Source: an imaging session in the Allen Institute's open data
# A motor cortex neuron that fires before and after licking, but earns water only before

The experimenter left a question in the notes for this session: is the conditioned neuron a lick neuron? The conditioned neuron was a single cell in a mouse's motor cortex whose activity pulled a water spout towards the mouth. The suspicion was reasonable. Nearly two in five cells in this patch of cortex became active with licking, and a mouse wired to one of them could fetch its water just by working its tongue.

The answer is no. The conditioned neuron sat near rest in the middle of a lick bout. It fired on either side of licking, once as the trial began and again as drinking ended. Only the first burst could earn anything. Late in the session the task grew harder, that useful burst faded and the mouse began to fail, while the unpaid burst still followed most of the remaining rewards.

## The circuit and the task

The cells lay 110 µm deep in primary motor cortex, about the top of layer 2/3, in a field just over half a millimetre wide. The mouse was an adult male of the Ai230 line, which carries the calcium indicator XCaMP-G and the light-gated channel ChRmine. Two-photon imaging followed 523 cells at 30 frames per second. The notes say that 30 inhibitory cells were stimulated with light before and after training, but do not identify them, so no cell here can be called excitatory or inhibitory.

Each trial began with the spout withdrawing, followed about 0.2 s later by a tone. The spout then stepped forward at a rate set by the conditioned neuron's brightness above a threshold. If it completed six or seven steps within 10 s, the next lick released water. After a reward, the neuron had to fall quiet before another trial could start. After a miss, the next trial came within about 2 s. The mouse did 114 trials in 22 minutes. The gain, meaning spout speed for a given brightness, was cut three times: to 57% of its first value at trial 14, to 44% near trial 51 and to 34% near trial 80.

In other work with this task, mice raised the conditioned neuron's activity within minutes while most surrounding cells changed little (Daie and colleagues, 2026, bioRxiv preprint). Everything else below comes from this one session unless marked otherwise. Signals are percentages above a cell's resting fluorescence, and a burst is a rise of more than 150%.

## 1. The conditioned neuron brackets the lick bout

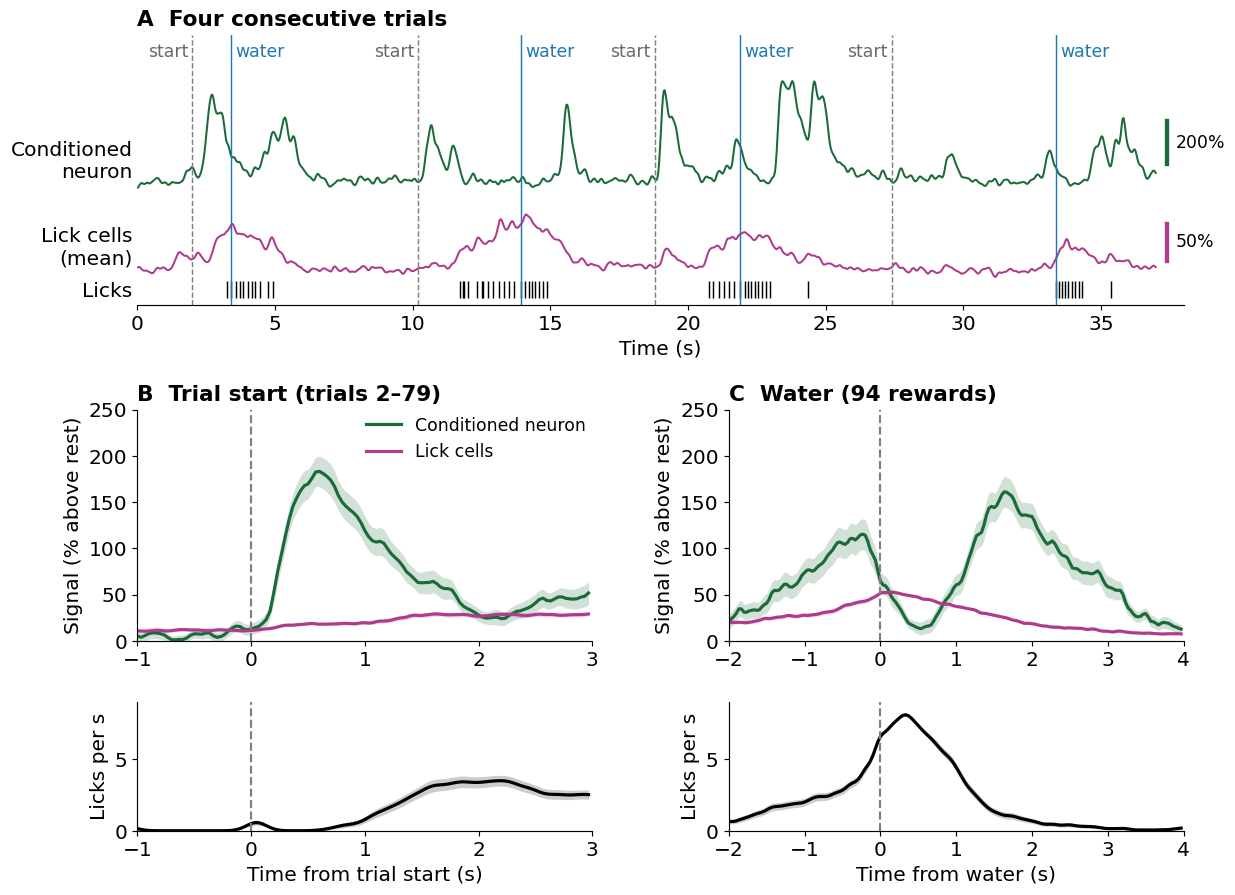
The neuron burst within 0.8 s of trial start on 50 of the first 79 trials. A burst began in a random window of that length about 15% of the time. This start burst began at a median of 0.25 s, well ahead of the licking, which typically began after more than a second. Its onset is too close to both the withdrawal and the tone to say which one triggered it.

The cell then returned to rest as the tongue took over. In the middle of lick bouts its signal averaged 6%, close to its level just before a trial and lower than in any of 1,000 time-shifted comparisons. Outside bouts it averaged 49%. Later in the spout's approach, bursts began a fifth as often during licking as without it. The cell's overall correlation with lick rate was −0.02.

A second burst followed 67 of the 94 rewards, where chance would give about 41. It began a median of 1.3 s after the water and 0.2 s after the last lick, though a quarter of these bursts began before licking had stopped. Few cells shared this pattern. Across the end of drinking, 77 cells lost activity and only seven gained it, the conditioned neuron by far the most. The after-drink burst could not move the spout, and larger ones went with longer waits for the next trial (rank correlation 0.31). Daie and colleagues describe a similar cost of activity after reward.

The second burst is not an exact stop signal. From trial to trial, an extra second of licking delayed it by only about 0.2 s. It did follow a slower change: when drinking shortened late in the session, from 1.16 to 0.72 s, the burst moved forward from 1.33 to 0.86 s after the water.

One guess is that the cell belongs to an action that alternates with licking, such as swallowing, resetting the jaw or moving the whiskers, and is inhibited or left undriven while the licking rhythm runs. Signals that mark the start and end of lick bouts are known in the cerebellum (Gaffield and colleagues, 2022, eLife), which is one possible source.

## 2. Its bursts probably accompany a movement

Not being a lick neuron does not make the cell independent of the body. No video was available, but the brain shifts slightly when a mouse moves, and those shifts are a rough record of movement.

Twenty-five bursts occurred more than a second from any lick or trial start. A small jerk of the brain accompanied 24 of them, against 51% of nearby quiet moments, and the amount of motion was 2.5 times greater. Only 4 of 56 other well-measured cells had peaks so closely tied to motion. At trial start the link was looser, but larger bursts still came with larger jerks (rank correlation 0.41).

Motion is very unlikely to have created the bursts optically. A shift of focus near trial 25, about three times the depth movement caused by licking, changed the cell's brightness by only 17%. The tissue surrounding the cell brightened by 3% at trial start, while the cell rose by 128%.

A plausible reading is that the mouse drove the spout with some brief movement that the lick sensor could not detect, and that this neuron commands or senses that movement. The start burst could also be partly sensory: in the published task, the spout carries a pole that the whiskers can feel.

## 3. The start burst set the pace, and it grew only in the first minutes

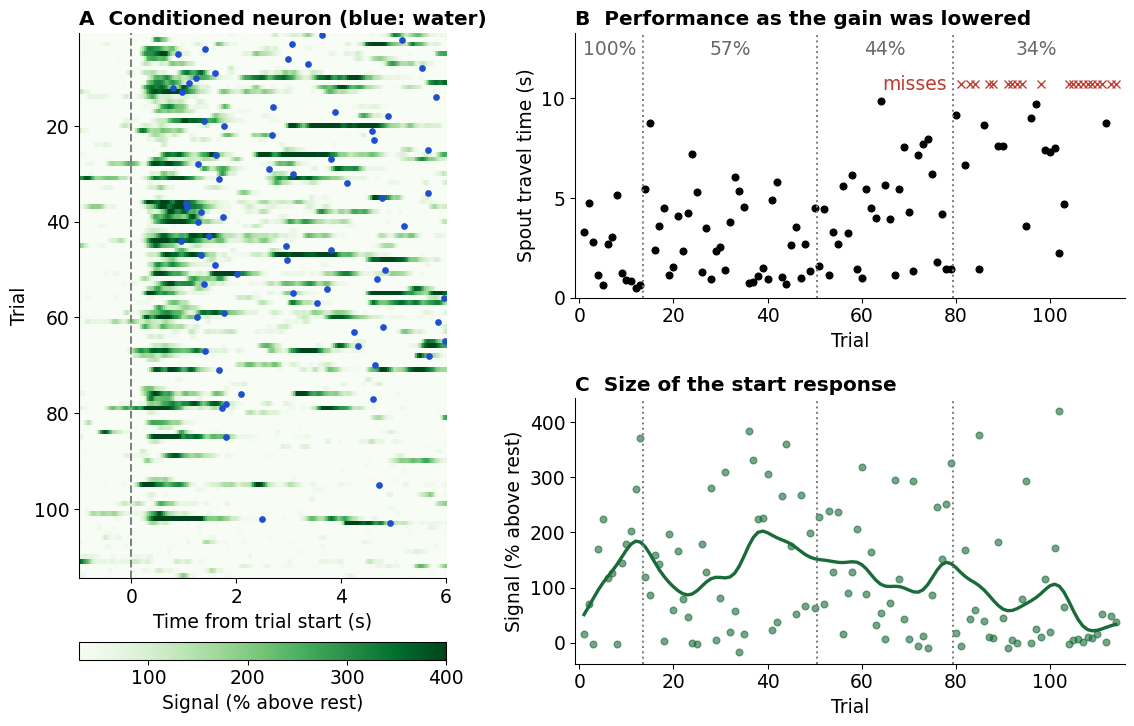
Over the first 79 trials the spout arrived in a median of 1.5 s when the neuron produced a start burst, and in 4.9 s when it did not. The apparatus guarantees some such relation. What it does not dictate is that the neuron should concentrate its effort at the very start of a 10 s window.

Early on, the cell behaved as if it were learning. Its start response grew from 28% on the first three trials to 235% on trials 9 to 13 (rank correlation with trial number 0.70, p = 0.007). This was among the three steepest rises in the field, and travel time fell from 3.3 to 0.8 s. The cell was also far busier in the task than at rest beforehand, with 11.5 bursts per minute against 2.6.

The growth did not continue. After the first cut in gain, the start response roughly halved over trials 14 to 25. It recovered to 162% over trials 26 to 50, a recovery that coincides with the shift of focus, and averaged 134% after the second cut. Across trials 1 to 79 there was no trend (0.04). The neuron never compensated for the weaker gain, and median travel time lengthened from 1.2 s at the first setting to 4.2 s at the third.

Nor was the mouse new to this cell at trial 1. In a five-trial run two minutes earlier, with an easier threshold, it had earned every reward within 1.2 to 2.8 s, with a start response about a third of the size reached on trials 9 to 13. The early rise may therefore have built on a response the circuit already had. New synaptic change is possible, but this session does not require it.

The previous trial mattered little. A start burst followed 66% of trials that had one and 61% of trials that did not. Late in the session, bursts were about as common after a miss (6 of 19) as after a reward (4 of 16). There were weak hints of a lingering state: responses were somewhat larger after quick trials, and when the cell was already slightly active. The other cells' activity just before the trial did not reliably predict the burst.

## 4. The useful burst faded while the unpaid one survived

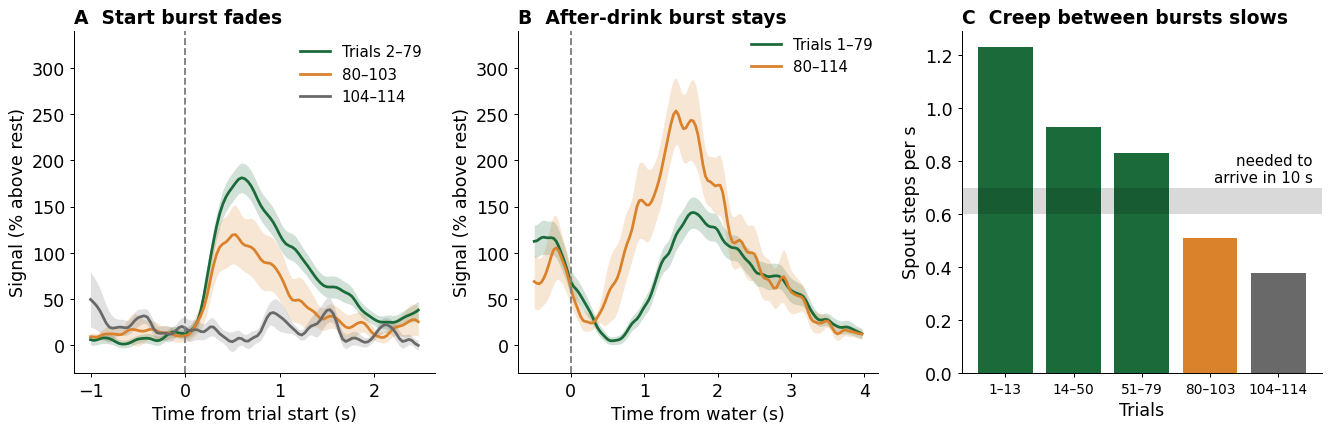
The mouse succeeded on all of the first 79 trials and, after the third cut in gain, on only 15 of the last 35. The share of trials with a start burst fell from 63% to 42% on trials 80 to 103, and to none of the final 11. When the burst did come it still worked. Nine of the ten late trials with a start burst were rewarded, against 6 of the 25 without one.

At first the loss was specific to trial start. On trials 80 to 103, bursts away from starts, licks and rewards continued at 6.1 per minute, against 6.8 earlier. The after-drink burst followed 13 of the 15 late rewards, compared with 54 of 79 earlier. It measured 197% against 113%, but in raw brightness it only matched its mid-session size. Late rewards did pick out the cell's better moments, since nine began with a start burst. Yet five of the other six were still followed by an after-drink burst, and across all 94 rewards the sizes of the two bursts were unrelated (rank correlation −0.01).

In the last 11 trials, which held only one reward, the decline was more general. The neuron burst just four times a minute. The 39 other cells that responded to trial start dropped from an average response of 28% to 9%, although the most reliable of them kept most of its response. Nine of those trials followed a miss, and these cells had already been responding as weakly after misses.

This suggests two routes to the conditioned neuron. One turns the start of a trial into action and depends on the animal's state. The other comes with drinking. Waning thirst could weaken the first, and the shorter drinking bouts fit that idea. The mouse still licked a median of 0.1 s after the spout arrived, but it had stopped reaching early. With the spout four steps along, it made 37 contacts in 48 s during the first 79 trials, and one in 44 s afterwards. Discouragement after the last cut in gain fits as well, and the two cannot be separated here.

## 5. The perfect early score did not require bursts

Between bursts the spout crept forward anyway, because the neuron's resting fluorescence flickered around the threshold. During the first 79 trials this creep averaged 0.9 steps per second and supplied 26% of all steps. Since 0.6 to 0.7 steps per second is enough to arrive in time, creep alone would usually have delivered the water. Indeed, all 12 early trials without any burst were rewarded, against 2 of 12 such trials later. Early on a burst bought speed, and success was nearly assured without it.

Then the gain was cut for the third time, and the cell's resting fluorescence sank by about a fifth from its mid-session level, ending below the threshold. Creep slowed to 0.51 and then 0.38 steps per second, too slow to finish (panel C above). The first miss came on trial 81. The dimming was probably partly optical, since the focus was still drifting and the median cell dimmed by 14%.

The collapse therefore had two causes that arrived together: creep stopped being enough just as the start burst became rare. The first 79 trials also gave the circuit little reason to make that burst dependable, since omitting it cost only about three seconds. That may be why it stopped growing.

## 6. The surrounding cortex follows licking, and works harder for a dry spout

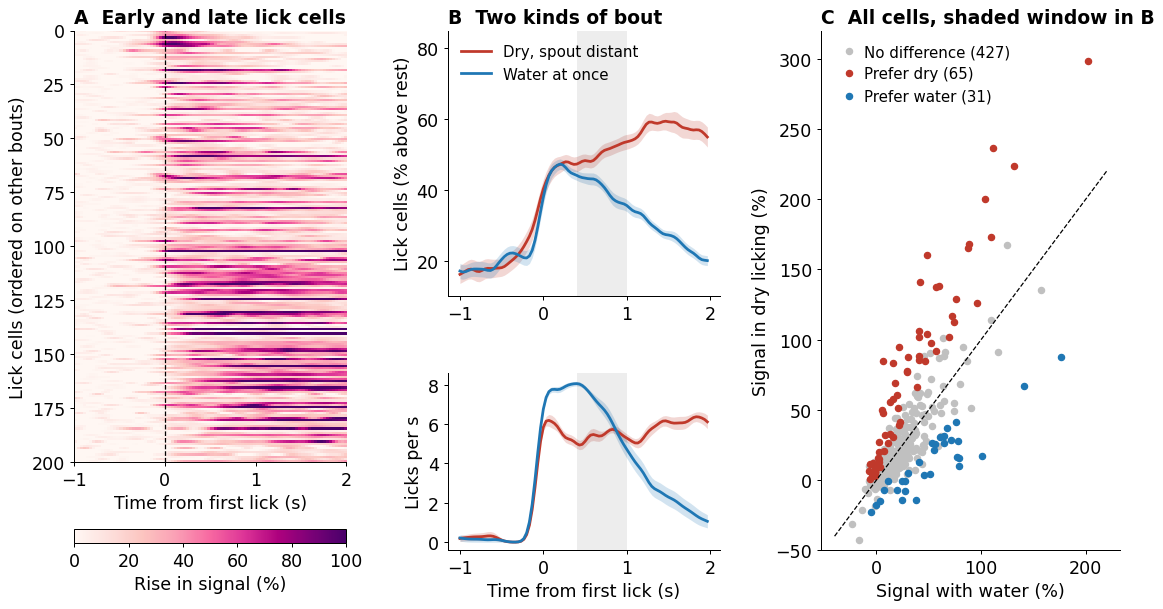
Of the 523 cells, 200 (38%) were reliably more active during licking. Their median rise was 28%, and 43 rose by more than 50%. Together they reached half their initial rise at about the moment the tongue first touched the spout. They differed in timing: some fired mainly at the opening of a bout, while more built up over the following second. The order of cells held on separate bouts (rank correlation 0.72), though calcium accumulation may exaggerate the slow group.

Licking moves the brain in depth, and this did distort the raw signals. The 200 cells passed two different corrections for that motion, and 80 of them were cells that the movement would have dimmed. Another 40 cells appeared suppressed, but only by a median of 8%, which is small enough to be leftover motion.

The lick cells did not simply count licks. On 33 trials the mouse touched the approaching spout for more than a second before any water came. On 38 others, water came almost with the first lick. Between 0.4 and 1 s into the bout, dry licking was slower, at 5.3 contacts per second against 6.8. Yet it drove the lick cells harder, 50% against 41% (p < 0.001). Across the field, 65 cells preferred the dry bouts and 31 the watered ones, where shuffled labels gave about four cells in all; stricter discounting of motion and stray light leaves two roughly equal groups. The population identified the kind of bout on 96% of held-out trials, against 65% for brain motion alone.

A dry spout was also a more distant spout, and tongue and jaw motor cortex is known to encode the direction of licks (Mayrhofer and colleagues, 2019, Neuron). But a longer reach explains the pattern poorly. Lick cells were no more active when the spout had further to come (rank correlation −0.10 across dry bouts). Their signal kept climbing as it approached, and turned down within half a second of the water, when licking was fastest. One guess is that they are driven hardest while the tongue seeks water, and relax once rhythmic drinking takes over.

## 7. The neuron's partners are few and scattered, and a third of cells show no link to the task

Only 40 cells (8%) responded to trial start, with a median rise of 27%. The conditioned neuron's 128% was the largest, about twice the next. It did not act alone: the simultaneous activity of the other cells predicted the size of its start burst on held-out trials (correlation 0.54, against at most 0.34 for shifted trials). Of the 39 other start cells, 24 were also lick cells, so the conditioned neuron was in the minority that dropped out once licking began.

Just seven cells tracked it with a correlation above 0.2, and the best reached 0.37. They lay a median of about 310 µm away, not reliably further than cells in general (220 µm). Its 21 neighbours within 50 µm had an average correlation of −0.01. Cells that fluctuated with it during the task tended weakly to have done so at rest beforehand (rank correlation about 0.3), although shared motion could account for part of that. This pattern hints at a scattered, existing group with a common input, and shows no local spread of excitation around the rewarded cell.

Another 190 cells (36%) showed no detectable relation to trial start, licking or the end of drinking. Weak signals explain some of this, but even among the better-measured half of the cells, 28% were unrelated to the task. Failure itself left no clear mark. When the 10 s ran out on a miss, seven cells changed their activity, about the number expected by chance.

## What the session suggests

Most task-related activity in this patch of motor cortex concerned licking. The cell given control of the spout belonged to a small minority active just before and just after the bout, probably along with some other movement. Its response at trial start grew over the first dozen trials, and then came and went.

The same neuron, in the same minutes, could fail to answer a trial's start and still fire strongly after a drink. Success with a single-neuron interface may thus depend on which of the cell's inputs the animal is engaging, as well as on the gain and the cell's resting brightness. That suggestion rests on one neuron in one mouse, and the movement behind its bursts remains unidentified.

